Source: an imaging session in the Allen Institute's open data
# After the picture has gone: excitatory cells of mouse visual cortex in the gaps between familiar images

One might expect the primary visual cortex to be most informative about a picture while the picture is on the screen. In this patch of one well-trained, running mouse, the cells identified a repeating picture best a fifth of a second after it had gone. About half of the neurons driven by the images stayed quiet during the flash and fired in the grey gap that followed, most of them for just one image out of eight. A few cells fired when the gap ran longer than usual. The strongest of these did so reliably when three things coincided: a missing flash, a particular image before it, and a mouse running rather than licking.

## The circuit and the task

The 85 recorded cells lie 175 micrometres deep, in layer 2/3 of primary visual cortex, and belong to a genetically labelled excitatory population. Such cells take visual input from layer 4, excite one another, and send their output to higher visual areas. Local inhibitory neurons, which were not recorded, control when they can fire. Activity was imaged 31 times a second with the calcium indicator GCaMP6f. Response sizes below are percentage increases in fluorescence, an indirect measure that favours bursts over single spikes.

The mouse, a four-month-old female, was head-fixed on a running disc. She watched a natural image flash for 250 milliseconds, followed by 500 milliseconds of grey, over and over for an hour. Now and then the image changed to another of the eight, and a prompt lick earned water. Licking too early postponed the change. About 4% of flashes were left out. She had seen these images in 25 earlier sessions. Five minutes of grey screen came before and after the task, and a 30-second movie, shown ten times, ended the session.

She was a hard runner, with a median speed of 49 centimetres per second, and typically slowed only to lick. She caught 116 of 130 changes. Everything measured here comes from this one session; results from other work and guesses are marked as such.

## Half of the image-driven cells fire in the gap

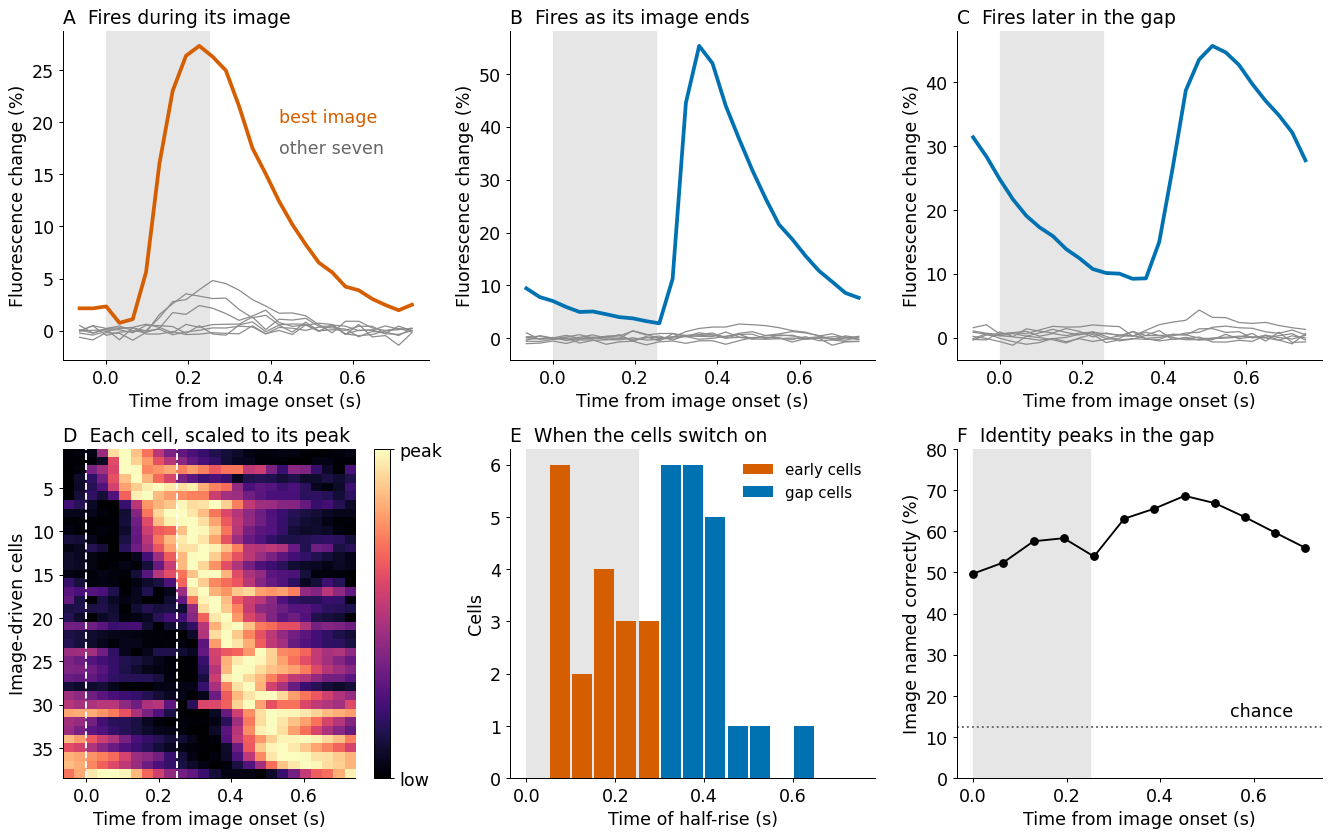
Thirty-eight of the 85 cells (45%) responded to an image reliably enough to be confirmed on separate presentations. They were very selective. In 30 of them, no second image evoked even half the best response, and in the median cell the runner-up evoked 22% of it.

Their response times formed a continuum (panels A to E; shading marks the image). The fastest reached half their peak 50 to 70 milliseconds after the image appeared. Eighteen cells, called early cells here, did so within 300 milliseconds. The other 20 were gap cells. Nineteen of these reached half their peak between 60 and 260 milliseconds after the image disappeared, and the last ramped up towards the next flash. Gap cells supplied seven of the ten largest responses, and their preferences covered seven of the eight images.

Slow fading of the calcium signal cannot explain them. Their fluorescence was flat or falling during the flash and rose afresh afterwards. The cell in panel B gained about 50% within a tenth of a second of its image ending, and almost nothing after the other seven.

As a result, the population identified the image best when the screen was blank (panel F). A tenth of a second of activity named the image correctly on up to 58% of held-out flashes while it was visible and on 69% in the middle of the gap. Chance is 12.5%; the curve starts near 50% because calcium lingers from the previous repeat. With a fifth of a second of activity, accuracy in the gap was 75%, and it fell to 40% without the gap cells. The neuropil, the mesh of axons and dendrites around the cell bodies, showed the reverse order, at 68% during the flash and 58% in the gap. The late code is therefore unlikely to be borrowed from that background, although the gap's lead shrinks to a few points if the background is left in the cells' signals.

The lead belonged to repeated images and fast running. On an image's first showing, flash and gap scored about the same, 45% and 47% from a tenth of a second. The lead also disappeared on repeats at which the mouse was slow.

The simplest mechanism is an offset response. When a picture gives way to grey, its dark regions brighten and its bright regions darken, which is itself a patterned stimulus. The later gap cells may be rebounding from image-specific inhibition. Both ideas are inferences: with only one flash duration, an offset response cannot be firmly separated from a much delayed onset response.

In monkeys, activity that outlasts a stimulus in this area predicts brief visual memory (Current Biology, 2021, PMC8699744). Here the firing seems to fade before the gap ends. Accuracy was still 56% just before the next flash, but much of that was lingering calcium. Fresh rises in fluorescence gave 32% during the flash, 47% in mid-gap and only about 20% at its end. When a flash was omitted, even the lingering signal sank to 27% a little over a second after the last image. Nothing in this session shows that the mouse used it.

## Some cells mark a change and others wait for repeats

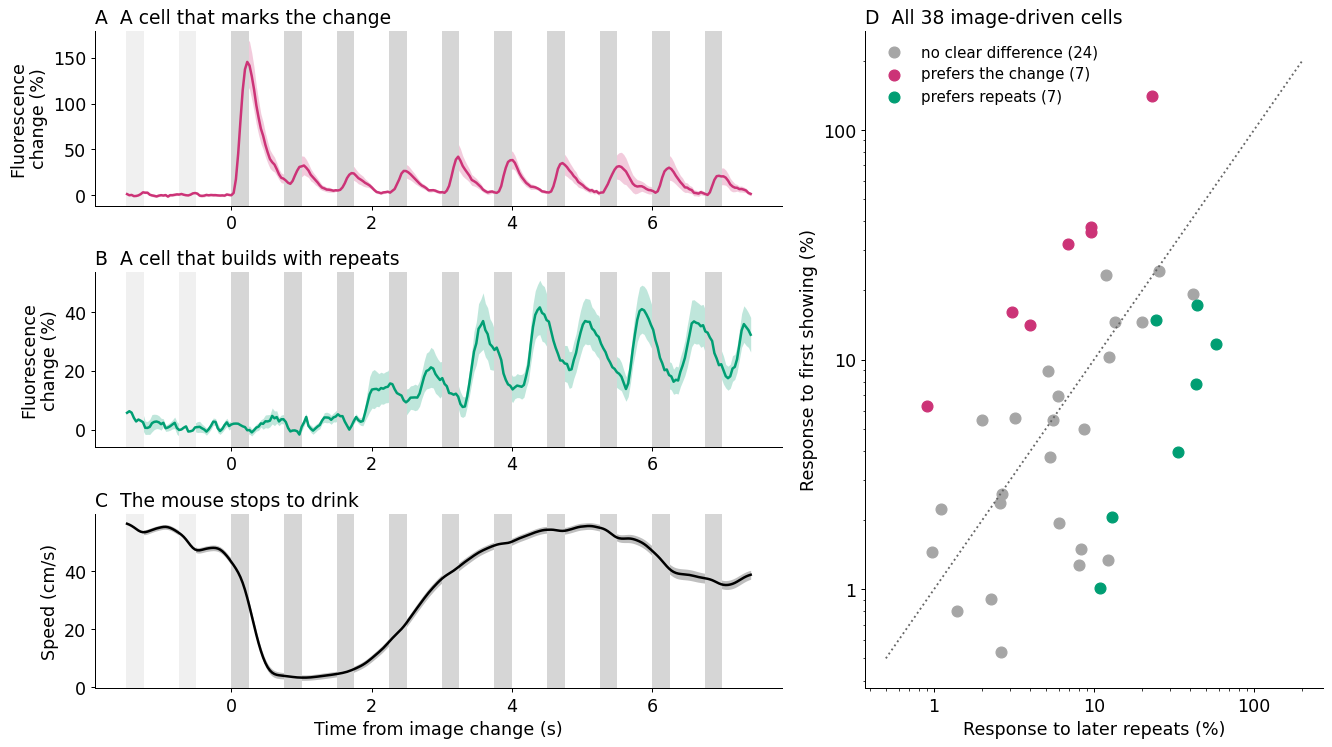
The usual finding in this task is that excitatory cells respond more to a changed image than to a repeated one. A model with synapses that weaken with use reproduces this, and cells that do the opposite were reported as a small minority (PLoS Computational Biology, 2021, PMC8480767). In this field the two kinds appeared equally common (panel D). Seven of the 38 cells preferred the first showing of their image and seven preferred later repeats, with running speed approximately matched. Averaged over all 38, each at its own response time, the first showing and the later repeats both gave 13%.

The change cells responded a median 4.6 times more strongly to the first showing, or about three times on flashes not used to pick them. The largest gave 140% to the change and 23% to later repeats (panel A). Most of the loss occurred by the very next flash. A single omitted flash, which lengthened the rest from 0.5 to 1.25 seconds, raised their response to 2.6 times its usual size. Licking did not account for the preference, since changes also drove them several times harder than repeats at which the mouse licked. Six of the seven were early cells. Fast depletion and recovery over seconds are what depressing input synapses would produce, though adaptation within the cell could do the same.

The repeat cells gave a median of only 18% of their later response to the first showing, and reached full strength at about the fifth flash, three seconds on (panel B). Five of the seven were gap cells. One further responder, whose elongated shape suggests a dendrite, built up much more slowly: from 2% over the first four flashes to 24% after half a minute of the same image.

The build-up needs caution, because the mouse stopped to drink after most changes and resumed running over the same three seconds (panel C). Compared only with repeats at which she braked and licked, the first showing gave 43% of the repeat response, and not all seven cells kept a clear difference. Part of the apparent build-up is thus the return of running, and part probably reflects stimulus history.

Other work has found depressing and sensitizing cells in similar numbers in mouse visual cortex, with the balance in each cell set by inhibition from parvalbumin and somatostatin interneurons (Nature Communications, 2022, PMC8873261). A gradual easing of inhibition is a plausible cause here.

## The cells that answer an omission also fire on a grey screen

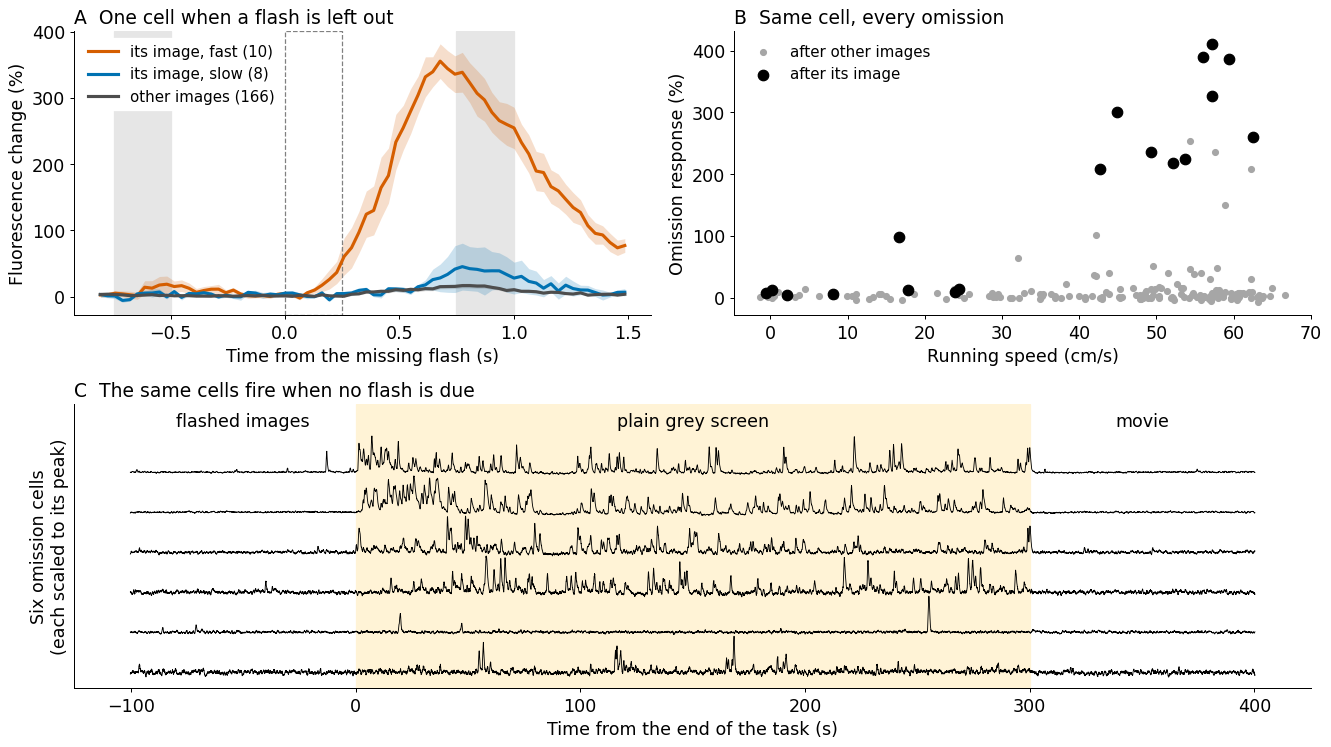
Six of the 85 cells became more active when a flash was left out. Five did so weakly, by 2 to 4% on average. They did not give a general alarm: in five of the six, the response depended on which image had been repeating, and four were most active after the same image.

The strongest cell had striking conditions (panels A and B). When one particular image was omitted and the mouse was running faster than 40 centimetres per second, it fired on 10 of 10 occasions, each time by more than 200%. When that image was omitted and she was slow or still, it exceeded 50% on only 1 of 8 occasions. She licked within half a second of all eight slow omissions and none of the fast ones, so speed and licking cannot be told apart. The cell exceeded 50% on 7 of 166 omissions of other images, and in none of 407 ordinary gaps after its own. The average burst began about 0.2 seconds after the flash was due and peaked near 0.7 seconds. The surrounding neuropil rose by only about 7%.

This resembles a prediction error for a specific picture, but the end of the session argues against that reading. When the flashes stopped for good, all six omission cells ranked among the eleven most active of the 85. Four went on bursting through five minutes of plain grey, long after any flash could reasonably be expected, and fell quiet when the movie began (panel C).

A more economical guess is that most images hold these cells down for longer than the normal gap. An omission lets them escape, and the preceding image sets how soon or how strongly. The fit is imperfect: only one of the six fired large bursts regularly on the grey screen before the task, and the strongest was itself excited by flashes of another image. Other work supplies a candidate for the release. VIP interneurons, which can disinhibit excitatory cells, are suppressed by familiar images and ramp up during omissions (eLife, 2020, PMC7043888). They are also more active during running (eLife, 2016, PMC5030095). Whether they gate these particular cells is unknown.

## Running acts on individual cells, in both directions

Nine of the 38 image-driven cells varied with running speed within a series of repeats of the same image. Seven were enhanced and two suppressed. The effects could be large. One gap cell responded by 7% when the mouse was below 20 centimetres per second and by 58% when she was above 45. Another went from 20% to 66%. A third, also among the strongest in the field, lost about a third of its response when she ran fast during the flash.

Pupil size and eye position explained little of this; eight cells kept their speed dependence with those taken into account. Brain movement is a harder rival, because the tissue shifted in step with speed. The two largest enhancements could be separated statistically from that shift, but most of the other effects could not. However, the resting brightness of these cells differed by less than 2% between slow and fast running, which argues against their simply leaving focus.

Running is known to raise the gain of visual cortex, though whether disinhibition is responsible is disputed (eLife, 2016, PMC5030095). A cell sitting near its firing threshold would turn a modest gain change into an almost all-or-none response, which may explain the largest effects. In this mouse, slowing nearly always meant licking, so the contrast is really between running and braking to lick.

## Before a false lick, the body gives more warning than these cells

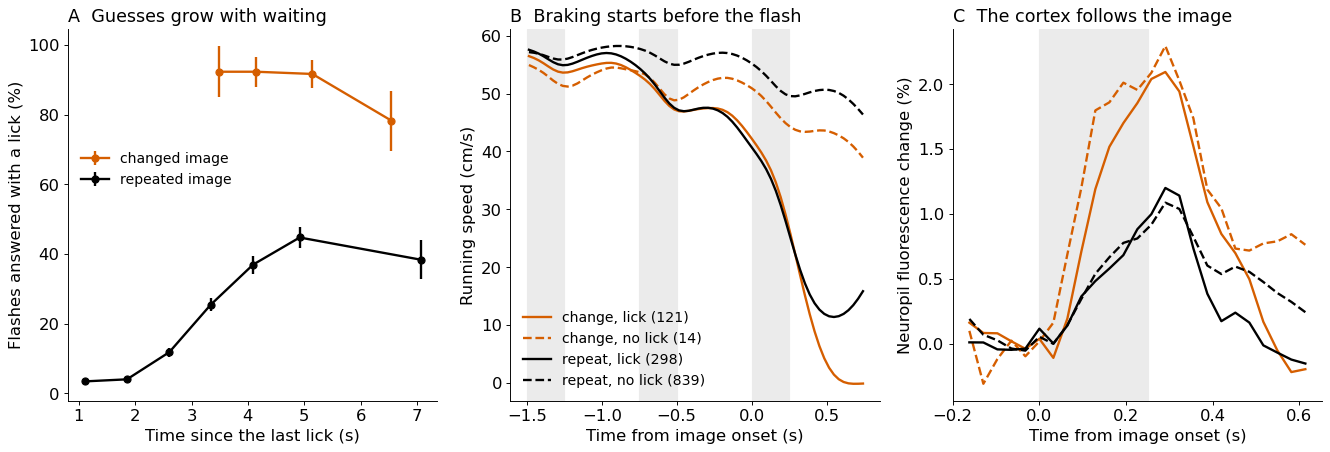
The mouse's 89% hit rate hides a great deal of guessing. She made 636 bouts of licking when the image had not changed, and licked on 12 of 19 sham changes. Her bouts came a median 4.6 seconds apart. The chance of licking at a repeated image rose from 4% soon after the previous lick to 45% after about five seconds (panel A). Real changes drew a lick about 90% of the time after similar waits, so she was using both elapsed time and vision.

Her guesses were under way before the flash they seemed to answer (panel B). Just before a repeat at which she would lick, she had already slowed to 45 centimetres per second, against 57 otherwise. Running speed alone ranked a coming lick above a withheld one 88% of the time. The 85 cells managed 71%, and fell to chance once speed, waiting time and image identity were accounted for.

Nor did this patch produce a false change signal (panel C). In the first quarter of a second, the neuropil rose by 0.67% before a false lick and by 0.68% when she held back. It rose by 1.5% for changes she caught and 1.8% for the 14 she missed. The cell bodies also responded at least as strongly on misses as on hits. The guesses probably arose elsewhere, in circuits that time and prepare actions. The misses may still have had a visual cause, since 13 of the 14 were changes to just three of the images.

After waits of more than three seconds, she licked at 71% of the flashes that followed an omission, against 34% of ordinary repeats and 45% of the omissions themselves. The change cells had partly recovered by the flash after an omission, and a downstream circuit could mistake a rested image for a new one, as the synaptic depression model predicts. The link is unproven: they were not reliably more active when she made this error than when she avoided it.

## Over the hour, activity shifts between cells

The population did not fade with an hour of repetition. The average best-image response was 11% in the first twenty minutes and 13% in the last, a difference within noise. Beneath that stable mean, 12 of the 38 cells drifted reliably, eight upwards and four downwards. One gap cell grew from 19% to 48%, while another shrank from 11% to 3%.

Activity on the blank screen changed as well. The strongest omission cell produced one large burst in the grey period before the task and 59 in the grey period after it, although the mouse averaged the same 39 centimetres per second in both.

Rising arousal is one candidate cause. The pupil widened by 16% from the first third of the task to the last, and the mouse was still working well at the end, catching 38 of 40 changes. Slow movement of the tissue is another, since the field slid sideways by between two and three cell widths and may also have moved in depth. Response changes were unrelated to changes in how brightly each cell stood out from its surroundings, which weighs against a simple focus effect. Even so, these drifts should not be taken as evidence of learning.

## Some cells quiet in the task respond strongly to a movie

The 47 cells without a confirmed image response were not all unresponsive. Thirty cells averaged more than 10% at their best moment in the movie, though a third of them reached that level on fewer than half the showings. Eighteen of the 30 came from the quiet group. The three largest movie responses, 155 to 192%, appeared on all ten showings. They came from cells that had responded by about 2% or less to every image in the final ten minutes of the task. Conversely, the three strongest image cells gave 3% or less to the movie. Across the population, the size of a cell's image response said nothing about its movie response (rank correlation 0.03).

The likely reason is narrow tuning: eight still pictures sample very few of the patterns, and none of the motion, that these cells might prefer. Familiar images are also known to recruit fewer excitatory cells than novel ones (eLife, 2020, PMC7043888), so training may have thinned the response further. This session cannot separate the two, and the mouse also ran less during the movie.

Taken together, these cells are selective for more than the picture. Whether one fires can depend on the image, on whether it has just appeared or just vanished, on how long it has been repeating, and on how fast the animal is moving. For much of the task the screen was blank, yet this small population still indicated which picture had just been there.

